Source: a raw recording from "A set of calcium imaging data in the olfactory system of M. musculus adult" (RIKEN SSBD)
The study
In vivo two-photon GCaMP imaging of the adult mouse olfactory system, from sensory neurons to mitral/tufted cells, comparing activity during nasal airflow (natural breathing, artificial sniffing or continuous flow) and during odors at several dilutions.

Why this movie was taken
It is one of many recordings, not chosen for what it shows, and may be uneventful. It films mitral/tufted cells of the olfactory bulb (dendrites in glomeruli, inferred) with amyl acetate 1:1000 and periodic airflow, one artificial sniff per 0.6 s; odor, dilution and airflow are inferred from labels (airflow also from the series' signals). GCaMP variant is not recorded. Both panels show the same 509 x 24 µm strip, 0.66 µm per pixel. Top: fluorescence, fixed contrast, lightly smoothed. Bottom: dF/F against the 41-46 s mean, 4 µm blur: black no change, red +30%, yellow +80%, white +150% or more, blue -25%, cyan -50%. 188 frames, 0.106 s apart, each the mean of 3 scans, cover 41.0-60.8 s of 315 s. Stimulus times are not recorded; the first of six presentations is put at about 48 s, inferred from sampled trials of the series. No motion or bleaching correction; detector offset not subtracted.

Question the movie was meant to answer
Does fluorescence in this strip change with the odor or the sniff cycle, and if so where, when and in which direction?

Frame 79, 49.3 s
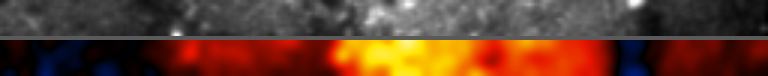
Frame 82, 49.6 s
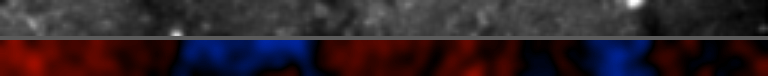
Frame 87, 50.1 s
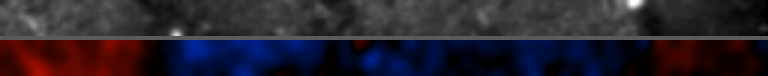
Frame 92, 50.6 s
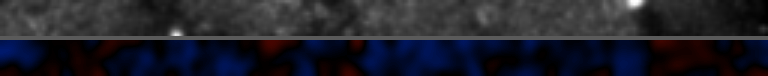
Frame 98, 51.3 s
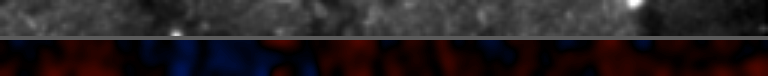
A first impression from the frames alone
A one-inhalation surge is followed by temporary loss of airflow response. Frames: the large response occupies one sniff only (48.8-49.6 s). The next inhalation brings no surge. The middle domain then sinks to about -8 to -10% and barely follows the pulses near 50.1-50.2 s, while the end segment has resumed cycling; pacing is clear again by 51.4-51.5 s. Inference: the loss is greatest where the surge was largest, which suits local adaptation, presynaptic inhibition, feedback inhibition or afterhyperpolarization. A very brief odor pulse would explain the missing second surge but not by itself the lost airflow response. Stimulus duration is unknown.

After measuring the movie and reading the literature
Brief damping of airflow rhythm after odor surge
After one very strong calcium surge, probably caused by odor, part of a mouse olfactory bulb mostly failed to follow one puff of the sniff rhythm and had recovered about one second later, while a neighbouring area was only slightly weakened; this was seen once.

This rests on one event. The clip holds one of six presentations, with no stimulus trace, no second movie and no drug test, so neither repeatability nor mechanism can be tested.

Each artificial sniff makes this strip of mitral/tufted processes brighten and dim every 0.6 s. At about 48.8 s one sniff triggered a far larger calcium rise, presumably odor: +262% in the middle domain, +182% to the right, +102% on the left. It filled one sniff and was not repeated.

The loss of airflow response afterwards is real for one cycle and partial for the next. From 49.9 to 50.5 s the middle domain's rhythm fell to 4.1 against 14.2±1.5, below 26 of 26 control cycles. It was 9.6 in the next cycle and 13.3 in the one after. The loss appeared in 19 of 20 middle sub-blocks and in 10 of 10 choices of window and fit. The right domain fell to 48%. The left kept 92%, so the air pulse arrived, but left was 8-12% low and below all its controls for three cycles, so a small global component is possible. A decay tail, motion or saturation does not explain the middle loss. Averaging three scans and smoothing affect control cycles equally.

Three parts of the original reading weaken. The cycle just after the surge cannot be scored in the middle domain, because an injected decay tail alone cuts the amplitude to 3.5-8.1. Recovery begins earlier than stated. And the loss is clearly greatest where the surge was largest only as a fraction of each domain's own rhythm (rho -0.75). Absolute dF/F loss across columns does not track the surge (rho 0.32, p 0.10). Raw losses of the four domains do rank with it, but middle and right are indistinguishable. Shared subtractive inhibition, most visible where pacing is weak, fits about as well as adaptation local to each domain.

The best account, inferred, is a short suppression after strong excitation. The nearest opened paper reports delayed self-inhibition growing with preceding firing in mouse mitral/tufted cells in vivo (PMC4801895). Adapting or suppressive glutamate input over successive odorant inhalations (PMC8059884) and GABA-B gain control (PMC8578712) are also published. Afterhyperpolarization, receptor adaptation and odor still arriving remain possible. What is left as new is at most one example of airflow pacing dropping after an odor surge. The likely source paper (Iwata 2017, inferred) was not accessible. Scoring the other five presentations in the same way would decide whether the loss follows the surge.

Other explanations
The first two are not exclusive of the main explanation.
1. Odor still present, with adapted, suppressed or phase-shifted odor responses on later sniffs. For: odor duration unknown; adapting and suppressive glutamate input over successive inhalations is published. Against: no clear phase shift (-9 to +25 ms, pre-odor SD 16 ms). About 0.25; untestable without a stimulus trace.
2. Shared subtractive or lateral inhibition, most visible where pacing is weak. For: similar template-subtracted deficits at 50.11-50.21 s in middle (-16/-22), right (-21/-15) and edge (-23/-14). Against: left lost least (-8/-9; raw 5.5 versus 19.6). About 0.35.
3. Weaker air pulse from valve switching. For: left at 65% in the first cycle (25.7 of 39.7), beyond its decay tail (at least 33), and 8-12% low for three more cycles. Against: cannot give 92% left and 29% middle in the same cycle. At most 0.1 as sole cause; a partial contribution is not excluded.
4. Decay, saturation or motion. Below 0.05 for 49.88-50.48 s.
5. Chance dip: below all 26 controls; below 0.02 for the dip. The link with the surge has n = 1.
6. Processing. Each frame averages 3 scans at 0.106 s, giving 5.7 frames per cycle, and the clip is smoothed. These apply equally to the control cycles, and shifting the fit window or dropping the slope term does not remove the loss. The excerpt hides the other five presentations, so it can make one event look typical.

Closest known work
Nearest: PMC4801895 (opened, passages read): in vivo optogenetic stimulation of mouse mitral/tufted cells gives delayed self-inhibition correlated with evoked firing (r = 0.76), with slow hyperpolarization peaking no earlier than 130 ms after stimulus end. Same: post-excitation suppression. Differs: light, single cells, no test of airflow pacing. Left as new: at most one example of airflow pacing dropping for one to two sniffs after an odor surge, unequal between domains.
PMC8059884 (opened): adapting or suppressive glutamate input over successive odorant inhalations. Differs: measured during odor.
PMC8578712 (opened): GABA-B presynaptic inhibition sets gain of inhalation-driven input; APV+NBQX reduced adaptation after the first inhalation. Differs: as above.
PMC3610170 (opened): glomerular GCaMP2 sniff responses habituate with sniff number during odor.
PMC4585128 (opened): habituation lasting minutes after 30 s odor, attributed to the periphery.
PMC6597857 (opened): artificial inhalation; suppression rare, some to clean air.
PMC7378796 (opened): sniff-locking of sensory neuron and mitral/tufted GCaMP.
PMC13116878 (opened): cites airflow-driven glomerular responses.
PMC5179112 and PMC6397952: opened, one Methods passage each, not informative.
PMC6666444 (Lecoq 2009): not available.

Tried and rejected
Decay tail: rejected for 49.88-50.48 s, accepted as a confound for 49.28-49.88 s. Motion and duplicate frames: rejected. Whole-field airflow failure: rejected as sole cause, but left is 8-12% low for three cycles. Window placement, slope term and region choice: middle loss survives 10 of 10 settings and 19 of 20 blocks; edge loss does not survive reliably (6 of 10). Dose relation: fractional only across columns; raw ranking over four domains is within noise for middle versus right. Phase shift: not clear. Replication: impossible here. My first version called the absolute loss unrelated to surge size and the left domain intact; both are narrowed here.

